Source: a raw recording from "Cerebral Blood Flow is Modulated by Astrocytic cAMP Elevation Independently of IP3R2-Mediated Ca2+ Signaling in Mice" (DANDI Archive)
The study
The authors ask whether a rise in astrocyte cAMP changes the diameter of brain blood vessels, and whether this needs calcium release through the IP3 receptor type 2. bPAC, a bacterial enzyme that makes cAMP under blue light, is expressed in mouse cortical astrocytes. Astrocyte cAMP, astrocyte calcium or labelled plasma is imaged, mostly through thinned skull.

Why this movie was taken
It is one of many recordings and was not chosen for what it shows. This is an awake female C57BL/6J control mouse, 10 weeks old, from the comparison group for the bPAC mice. One-photon macroscope view of somatosensory cortex from above, 560 nm excitation. A red astrocyte calcium indicator brightens as calcium rises; vessels are dark and single cells are not resolved. Left: fluorescence, fixed contrast. Right: smoothed change from the first 14 s (mid-grey none, white brighter, black dimmer; ±51.4%). Blue light is on from 14.2 to 15.2 s; an even flash then is light leaking into the camera. Clip 0 to 89.4 s, 150 frames about 0.6 s apart, each averaging 3 raw frames (5 Hz), an excerpt of a longer recording. Motion and bleaching are uncorrected; blood volume, movement and bleaching also change brightness. Spatial scale not recorded.

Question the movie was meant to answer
Without bPAC activation, does the cortical astrocyte calcium signal change around a blue-light pulse, and if so when and where?

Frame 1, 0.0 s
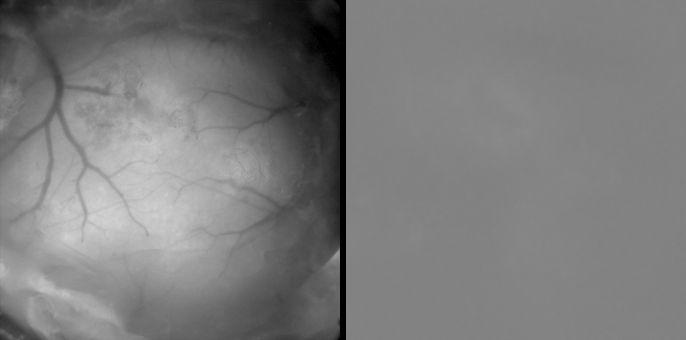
The cortex of an awake mouse is seen here through thinned skull, with its astrocytes reporting cytosolic calcium through a red indicator. Astrocytes tile the grey matter, wrap synapses with fine processes and press endfeet onto vessels. Work elsewhere shows that noradrenaline released during arousal acts on their Gq-coupled receptors, and IP3 then opens type 2 receptors on the endoplasmic reticulum, often raising calcium across wide areas within seconds. Surface vessels branch over the tissue and show dark, because haemoglobin absorbs the light and plasma carries no indicator; the thick branching trunk and the finer trees entering from the opposite edge cannot be sorted into arteries and veins from one frame.

This mouse lacks bPAC activation, so the blue pulse at 14.2 s should not make cAMP in astrocytes. It tests what remains: light itself, possibly seen or felt by the animal, heating, and spontaneous arousal.

For now the astrocyte network is near its resting calcium level. The change map is almost uniformly mid-grey, with only a very faint brighter patch over the central cortex that is too weak to call an event. The uneven raw brightness probably reflects expression, illumination and bone thickness rather than calcium differences.

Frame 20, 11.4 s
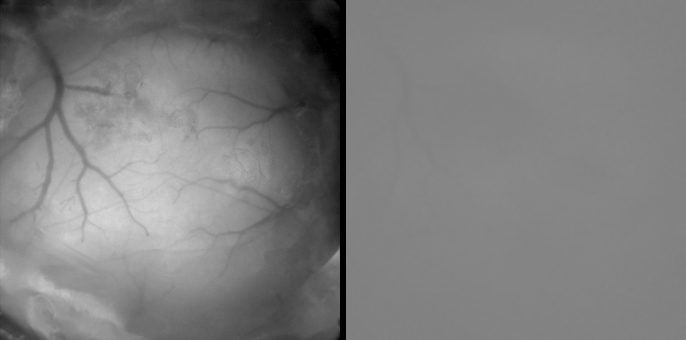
The astrocytes stay near resting calcium through this pre-stimulus stretch. The cortex-wide signal dims to about 2% below baseline by 8.4 s, then climbs about 3% within little more than a second and sits near 2% above baseline by 11.4 s, while the faint central patch at the start has gone. These drifts are too small to call calcium events, and blood volume or illumination could produce them.

The clearest hint of change is vascular. By 11.4 s the thick branching trunk and its daughter branches are faintly darker than their own baseline, while the trees entering from the opposite edge show no comparable outline. Slightly more haemoglobin in the light path would do this. The tree does not widen measurably, so a spontaneous dilation is not shown, and nothing here tells arteries from veins. In awake cortex elsewhere, vessel calibre and blood content fluctuate spontaneously and with movement. Since the blue pulse has not yet come, light cannot be the cause.

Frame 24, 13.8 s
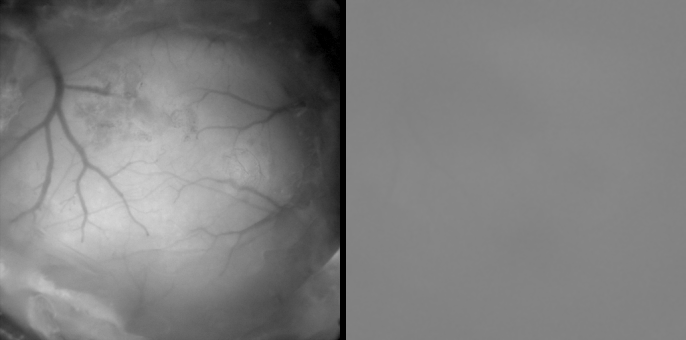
The astrocyte network is still at resting calcium in the last frame before the blue pulse. The change map stays close to mid-grey across the cortex, about 2% above its baseline mean, with no focus or spreading wave, so a calcium rise after 14.2 s would start from a quiet baseline. Because these same seconds help define that baseline, a slow drift within them would be partly hidden.

The thick vessel tree's dark outline weakens by 12.0 s but does not vanish, and part of it persists to 13.8 s. The tree keeps its starting width, and the tissue shows almost no displacement, so neither a dilation nor brain movement is shown. A small, fluctuating rise in the tree's blood content remains possible, though the change is barely above the scatter of the measurement.

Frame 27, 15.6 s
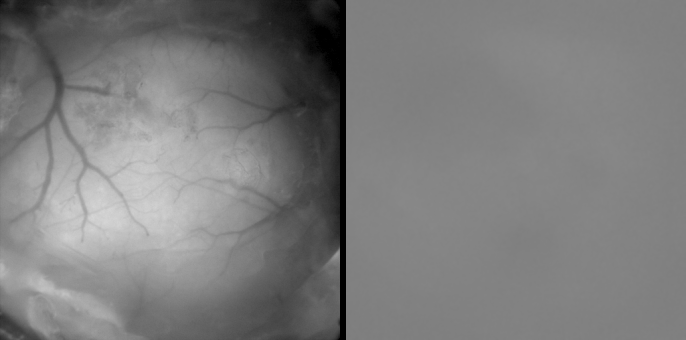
The astrocyte network shows no calcium response that outlasts the blue pulse: by 15.6 s, about 0.4 s after the light ends, the cortex is back at its pre-pulse level. The brightening at 14.4 and 15.0 s covers tissue, vessels and margins together and ends with the light, so it is leaked light. It is proportionally stronger toward the dim margins, as expected for light added to a weak signal. The brighter patches beside the trunk's side branch match mottled texture already visible there and vanish too, so they are probably bone or surface material scattering blue light or fluorescing under it, not local astrocyte activation.

A small calcium change during the pulse could be hidden by this leak. The quiet afterwards argues against a large, immediate effect of light on the cells or indicator, but does not exclude a later response: arousal-driven astrocyte calcium elsewhere often lags by one to several seconds.

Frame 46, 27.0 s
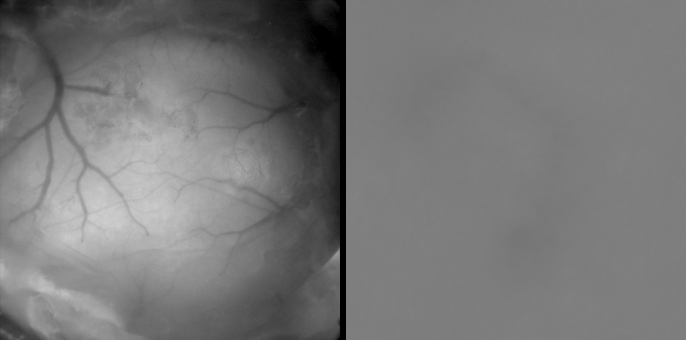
The astrocytes show no calcium rise in the nearly 12 s after the blue pulse: no part of the cortex brightens into a focus or spreading wave. This covers the several-second lag I allowed for an arousal response, so a strong one is now unlikely, although a weak rise could be masked by dimming.

Instead, the cortical signal holds its pre-pulse level until about 19 s, sinks by roughly 3% by 23 s, and then stays low. The dimming is deepest in a faint arc from beside the thick trunk, around the central cortex, to a patch on its far side. Both ends of the arc were already slightly lower than their surroundings just before the pulse, so the pattern did not begin with the light. The arc follows no visible surface vessel. Slightly more blood in the capillary bed could absorb more light there; a small calcium fall is also possible. Bleaching may add to the overall decline but does not readily explain the arc. The timing alone does not tie any of this to the pulse.

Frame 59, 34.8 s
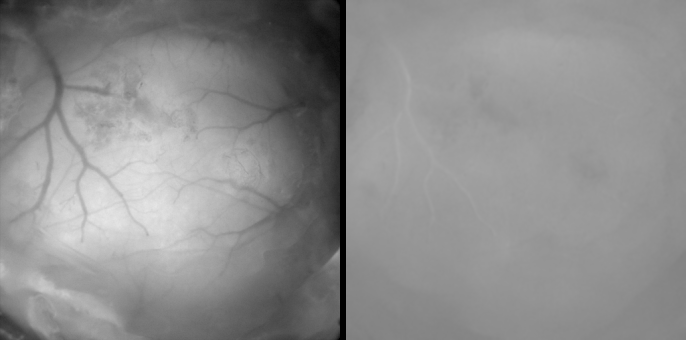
The astrocyte network now begins a widespread calcium rise, about 18 to 19 s after the blue pulse ended. The cortex stays low and quiet through 32.4 s, recovers slightly at 33.6 s, then reaches about a tenth above baseline almost everywhere by 34.8 s, too fast and broad for drift. No spreading front is resolved. Spontaneous arousal or movement, with noradrenaline acting through IP3, would fit: the brain shifts very slightly sideways at 34.8 s, probably because the animal moved, although behaviour is not shown. The long delay makes a direct effect of the pulse unlikely.

The mottled area by the trunk's side branch and a textured patch near the opposite trees brighten less. The first brightened most under leaked blue light, so stray blue light is a poor explanation; surface material may hide or dilute the astrocyte signal there. The thick tree brightens proportionally more than its surroundings as it narrows by about 5%. Large draining veins elsewhere lose haemoglobin at locomotion onset [PMC11931294], so this tree may be venous. A haemodynamic contribution to the wider signal remains possible.

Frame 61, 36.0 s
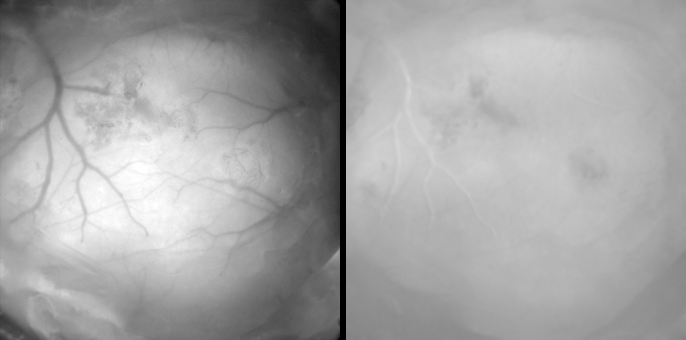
The astrocyte network is in a strong, cortex-wide calcium rise that steepens through 35.4 s and reaches roughly a quarter above baseline over much of the cortex by 36.0 s, with no plateau yet. A change this large and fast is hard to explain by blood volume alone, so I now give the haemodynamic contribution less weight. Nearly synchronous activation, without a visible front, fits a diffuse signal such as noradrenaline reaching many astrocytes at once better than calcium passing from cell to cell. That remains an inference, since behaviour and noradrenaline are not recorded.

The mottled area and the textured patch lag further behind, consistent with surface material diluting the astrocyte signal there. The thick tree still brightens proportionally more than the tissue beside it, and it is now clearly narrower than at rest, by about 6% overall and about a tenth in part of its trunk. The opposite trees stay close to their starting width, so a change of focus is a poor explanation. A draining vein losing blood as the animal moves would fit, though movement itself is only inferred.

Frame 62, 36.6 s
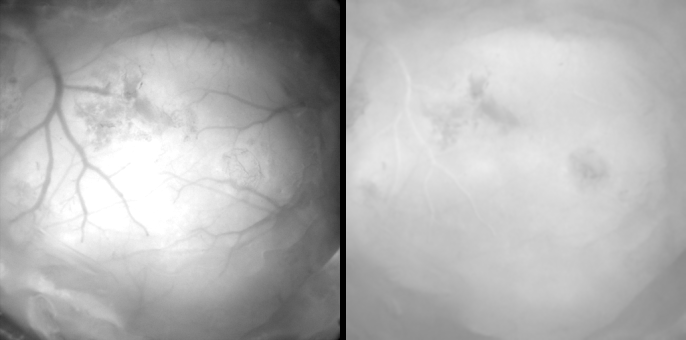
The astrocyte network keeps gaining calcium across the cortex, climbing from roughly a quarter to about a third or more above baseline within 0.6 s, with no plateau yet. The rise is strongest over the central cortex and toward the border beyond the mottled area, and weaker near the outer margins. Since all these areas climb together, this looks like one shared drive with regional differences in strength or indicator signal, not a wave passing between cells. Small vessels fade from the brightest raw area because the display saturates there, not because they closed.

The thick tree's extra brightening begins to shrink as the surrounding tissue catches up, yet the tree itself stays about 5% narrower than at rest. The outline is therefore fading because the astrocytes around the vessel now glow more, not because the vessel has refilled. The mottled area and textured patch still lag, as expected if surface material covers the astrocytes there.

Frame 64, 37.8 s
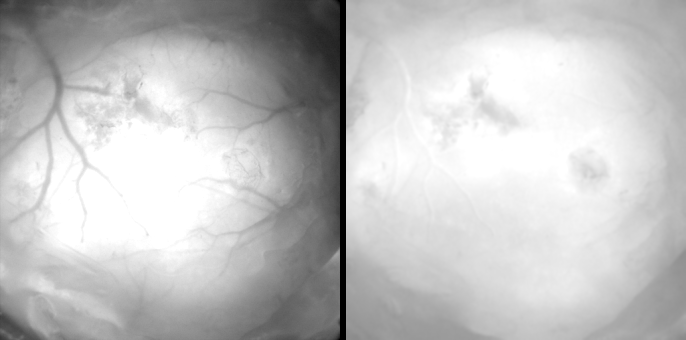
The astrocyte network is close to its calcium peak, about 4 s into the rise. Much of the cortex now lies roughly 40 to 50% above baseline, but the climb has slowed sharply, from about 9 points per frame at 36.6 s to under 4 by 37.8 s. The central band between the mottled area and the textured patch reaches the map's 51.4% limit, as does cortex beyond the mottled area, where the unsaturated raw signal gives about 52%, so little height is hidden there. Growth over seconds across the whole field fits sustained IP3-driven release from the endoplasmic reticulum in many astrocytes, probably under a shared noradrenergic drive that pumps are now beginning to balance. The central band leads in strength, not clearly in time, so it does not show a wave.

The thick tree's bright outline keeps fading as the tissue overtakes it, but the tree remains about 6% narrower than at rest.

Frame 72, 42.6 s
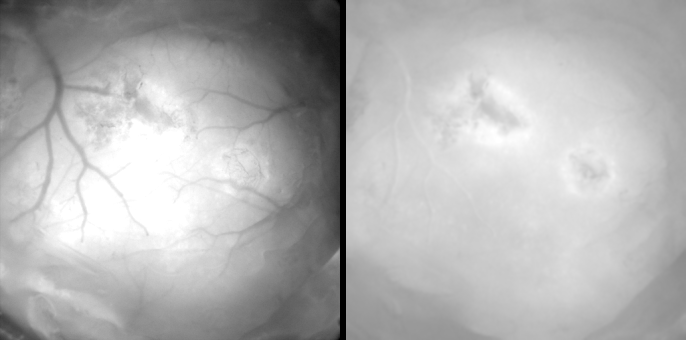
The astrocyte network holds its calcium peak from about 37.8 to 39.6 s, near 45% above baseline on average, and then begins to recover. By 40.2 s most of the cortex is dimming, and by 42.6 s much of it is a little over a third above baseline. Cortex beyond the mottled area turns first, and the two patches one to two seconds later, but no front travels. The shared drive is probably weakening while pumps return calcium to the endoplasmic reticulum (SERCA) or expel it. The decline is slower than the rise and the cells remain well above rest.

Astrocytes bordering the mottled area and textured patch stay at or near the map's limit, forming bright rims as their surroundings fall. The unclipped part of the textured patch's rim peaked no higher than strong cortex elsewhere, so the rims stand out mainly because they decline later. Surface material alone would not readily give such rims; these may be injured or injection sites edged by reactive or strongly expressing astrocytes, which weakens my shielding explanation. The thick tree remains about 5% narrower than at rest.

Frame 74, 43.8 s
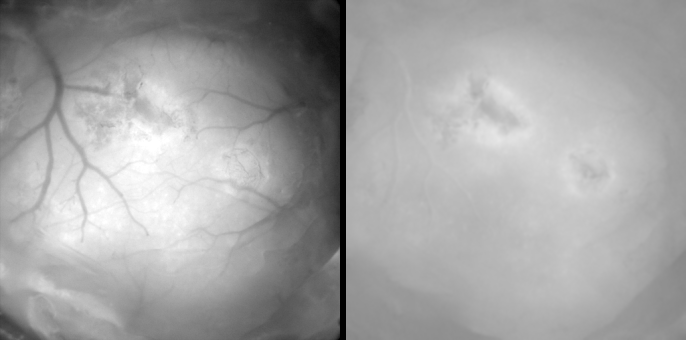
The astrocytes are now losing calcium faster. Much of the cortex falls from a little over a third above baseline at 42.6 s to about a quarter by 43.8 s, after a near pause around 42 s and more steeply than the average decline since the peak. I earlier called the decline slower than the rise; it still is, but by less in this stretch. A fading shared drive, with SERCA and plasma-membrane pumps now outpacing IP3-driven release, would fit. Blood volume increasing after arousal could also absorb more light and exaggerate the fall, but blood volume is not measured.

The central cortex, among the strongest areas during the rise, keeps only a small lead over its neighbours, and the cortex around the thick tree's lower branches is falling ahead of the rest. The rims around the mottled area and textured patch drop below the map's limit and dim at much the same rate as their surroundings, about a second behind. This favours a delayed recovery there over failed clearance. Fine vessels reappear only because the raw display is less saturated.

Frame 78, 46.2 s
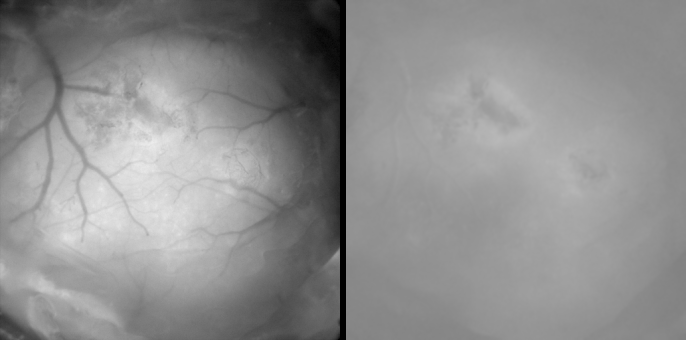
The astrocytes continue clearing calcium across the whole cortex, and much of it falls from about a quarter above baseline to roughly 14% by 46.2 s. The fall is stepped: it eases until 45.0 s, then steepens again by 46.2 s to nearly its earlier rate. Pumps working on a shrinking calcium excess would by themselves slow smoothly, so a drive that ebbs in stages, or extra blood absorbing light, probably shapes this stretch as well.

The cortex around the thick tree's lower branches and tips is now distinctly lower than its surroundings. Those astrocytes are probably recovering earlier, although extra capillary blood absorbing light there could look the same.

The rims around the mottled area and textured patch stay slightly above neighbouring cortex but keep falling, about a second behind it. Their continued fall favours a later recovery over failed clearance. The thick tree keeps only a faint bright outline and has regained about half of its lost width.

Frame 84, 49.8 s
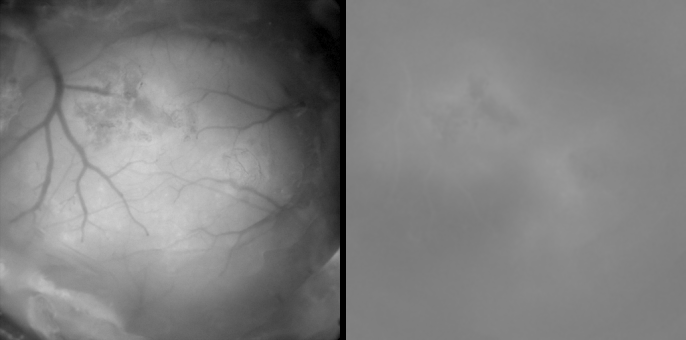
The astrocyte network has nearly finished clearing its calcium load, about 16 s after the rise began. Much of the cortex falls from about 14% above baseline to about 4%, mostly by 48.6 s, and the decline keeps slowing. This slowing tail fits SERCA and plasma-membrane pumps working on a dwindling excess, without renewed IP3-driven release. Because the signal sat slightly below baseline before the rise, recovery may still be incomplete.

The trough around the thick tree's lower branches reaches baseline first. Those astrocytes may simply recover earlier; extra blood in the tissue could also lower the signal there. The rims keep fading, and the clearest remnant is a diffuse patch on the central side of the textured patch. This residue stays put, so it suggests local lag, not a new wave. The thick tree has returned to within about 2% of its starting width.

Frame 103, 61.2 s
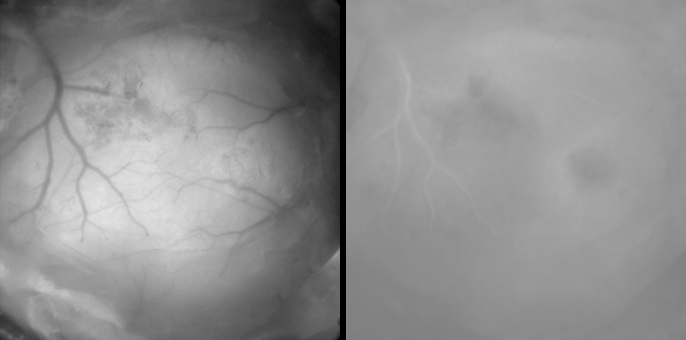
The astrocyte network finishes clearing its first calcium load, then starts a second widespread rise. The signal slips below baseline by 54 s and reaches about 3% below at 57.6 s, lowest around the thick tree's lower branches, so the recovery I called possibly incomplete is now done. It turns upward at 58.2 s, and by 61.2 s much of the cortex is roughly an eighth above baseline, with no travelling front. This comes about 25 s after the first onset with no new blue pulse. Recurring spontaneous arousal, with noradrenaline reopening IP3-driven release, fits better than a response to light, though behaviour is unrecorded.

The mottled area and textured patch lag again, so their weaker early response is a stable local property. The thick tree brightens abruptly at 58.2 s, while the cortex is still below baseline. It narrows by about 3% within that frame and the tissue again shifts very slightly sideways. This repeats the first onset and cannot be scattered astrocyte light. A draining vein losing blood as the animal moves would fit [PMC11931294].

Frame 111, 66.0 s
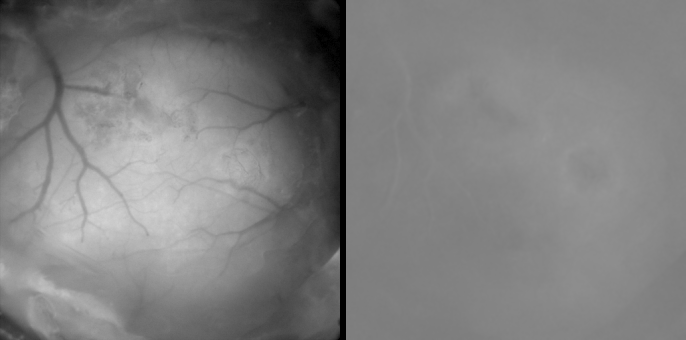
The second astrocyte calcium rise peaks and largely collapses in this interval. Much of the cortex climbs from roughly an eighth to about a fifth above baseline by 63.0 s, is falling clearly by 64.2 s, then drops to a few percent by 66.0 s, mostly between 64.2 and 65.4 s. Measured from its own starting level this event is about half the height of the first, and it lasts about half as long, so a weaker or shorter shared drive probably released less calcium. Stores or receptors still recovering from the first release could also limit it; astroglia of the cerebellum are reported to have a refractory period after locomotion [PMC7710743]. The steep fall may be exaggerated by more blood absorbing light.

The spatial sequence repeats in weaker form: the region around the thick tree's lower branches recovers early, while faint rims linger around the textured patch and mottled area. The thick tree's bright outline is strongest at 61.2 s and fades by 63.0 s as tissue catches up, while the tree stays about 5 to 7% narrower than at first. By 65.4 s it is back within about 2%.

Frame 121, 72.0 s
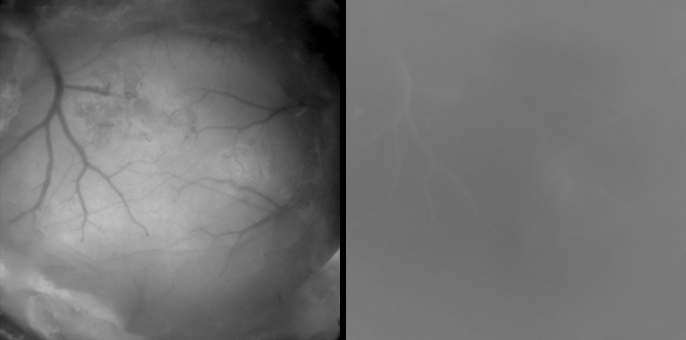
The astrocyte network finishes clearing its second calcium load and settles about 5% below baseline. The signal crosses baseline at about 67 s, keeps sinking until about 70 s, then nearly levels off. A smaller undershoot followed the first event. Pumps briefly lowering calcium below rest, more capillary blood absorbing light, or bleaching could each contribute. The region around the thick tree's lower branches is again lowest, where the signal recovered early both times.

The textured patch loses its dark centre as the surrounding astrocytes fall to its level, as expected of tissue that responded less. A faint diffuse remnant persists on its central side, where the first event also ended, so this local lag is probably a stable property.

The thick tree becomes more clearly outlined by 70.8 to 72.0 s, and the opposite trees gain faint outlines, with no calcium rise under way. Much of this grows gradually from about 67 s in both sets of vessels, as expected if vessels simply dim less than the tissue. A very slight sideways tissue shift at 71.4 s suggests a small movement that did not recruit the astrocytes.

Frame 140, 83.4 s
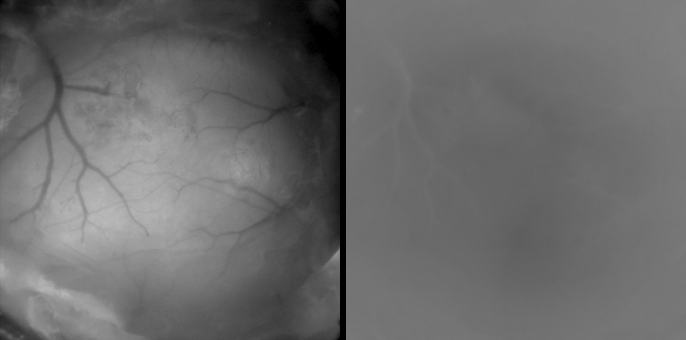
The astrocyte network stays quiet and its signal sinks further after its brief levelling at about 72 s. The cortex dims from about 5% to 10% below baseline by 80 s, then starts a slight recovery; the lower central cortex ends deepest, a little over a tenth below baseline. The lingering remnant beside the textured patch is gone by about 78 s, so the last local calcium excess has probably cleared.

The fall is too slow and lasting for a calcium event. Lower resting calcium after the two releases, more blood in the capillary bed and bleaching could all contribute. Bleaching is unlikely to be the whole cause: it would not explain the regional pattern or the upturn after 80 s, and the same mouse under anaesthesia lost only 3 to 4% over an equally long recording.

The mottled area, which responded less in both rises, now dims less than the band beside it, consistent with weaker indicator signal there. The thick tree stays faintly outlined with little further change in width, favouring vessels simply dimming less than the tissue.

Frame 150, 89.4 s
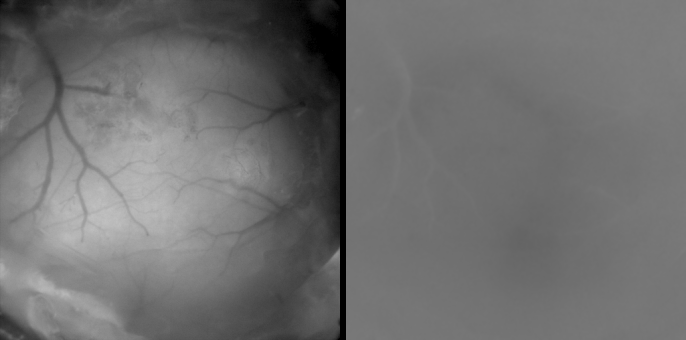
The astrocyte network stays quiet to the end of the clip, with no third calcium rise. The cortical signal recovers from about 9% to 6% below baseline by 86.4 s, dips again by about 88 s, and ends between 6 and 7% below, still lowest in the lower central cortex. Irreversible bleaching cannot produce an upturn, so at least part of the earlier dimming was reversible: a slow change in tissue blood volume, or resting calcium returning from an undershoot, would fit. The thick tree keeps a faint outline and nearly its starting width.

In this recording, the astrocytes showed no clear response during or soon after the blue pulse. They rose widely 18 to 19 s after it ended, and again about half as strongly about 25 s later, each time with a slight tissue shift and narrowing of the thick tree. In other awake control recordings of this dataset, similar rises recur at different times, one of them beginning before the pulse, and none appears in the same mouse under anaesthesia. Recurring arousal or movement is therefore the likelier cause, but without behaviour a delayed effect of the light cannot be excluded.

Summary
Astrocytes tile the cortex between synapses and vessels. Work elsewhere shows that noradrenaline rises before arousal-linked astrocyte calcium events [PMC10089924], and that astroglial alpha-1A receptors are needed for them in the cerebellum [PMC7710743]. Here the network stayed near resting calcium before the blue pulse (14.2 to 15.2 s). The flash at 14.4 and 15.0 s was leaked light, and only about 3% dimming followed.

Calcium began rising widely at 33.6 s, held a peak near 45% above baseline from 37.8 to 39.6 s (slightly clipped by the map), fell in steps, and had nearly cleared by 49.8 s. A second rise began at 58.2 s, peaked at about a fifth above baseline near 63 s and fell to a few percent by 66.0 s. The signal then sank to about 10% below baseline by 80 s and partly recovered by 89.4 s.

Both rises covered the cortex without a resolved front, which fits a shared drive, probably spontaneous arousal or movement. Each onset came with a very slight sideways shift of the tissue and a narrowing of the thick vessel tree by about 5%. Pumps returning calcium to stores or expelling it would explain the recovery. Behaviour and blood volume were not measured.

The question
The movie answers this partly. Without bPAC activation, the astrocyte calcium signal does change, but not clearly during or soon after the pulse: frames from 15.6 to 32.4 s show no rise. The leak hides small changes during the light itself. The signal rises across almost all the visible cortex from 18 to 19 s after the light ends (33.6 s onward), and again about half as strongly from 58.2 to 66 s. Two patches respond less and peak later in both.

When and where are therefore fairly clear, but cause is not. Other awake control recordings show similar rises at variable times, one beginning before its pulse, and the same mouse under anaesthesia (shorter pulse) shows none. Recurring spontaneous events are likelier than a delayed light effect, yet these few trials without behaviour cannot separate them. Weak changes remain confounded by blood volume, movement and bleaching.

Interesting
1. The thick tree narrows at both onsets, by about a tenth in part of its trunk, while the opposite trees barely change; at 58.2 s this comes before the cortex is above baseline. Large draining veins elsewhere lose haemoglobin at locomotion onset [PMC11931294], so this tree may be venous. Confidence in the narrowing is high, in its cause moderate. Reflectance imaging with a running-wheel record would test it.

2. Two patches, one mottled and one textured, reach about four fifths of the surrounding rise, with bright rims that decline about a second late (42.6 s; fainter in the second event). They may be injured or injection sites edged by reactive or strongly expressing astrocytes, or surface material may cover them. GFAP and indicator histology would test it.

3. The second rise is about half the height and duration of the first. Weaker arousal, or stores and receptors still recovering, could explain it. Pupil and noradrenaline-sensor recording across many events with varied intervals would separate them.

4. Similar regions, an arc around the central cortex and a lower central patch, are lowest at 27.0 s, before any rise, and at 89.4 s. This suggests a stable regional property, perhaps capillary blood volume. Confidence is moderate. Haemoglobin reflectance imaging and a calcium-insensitive fluorophore would test it.

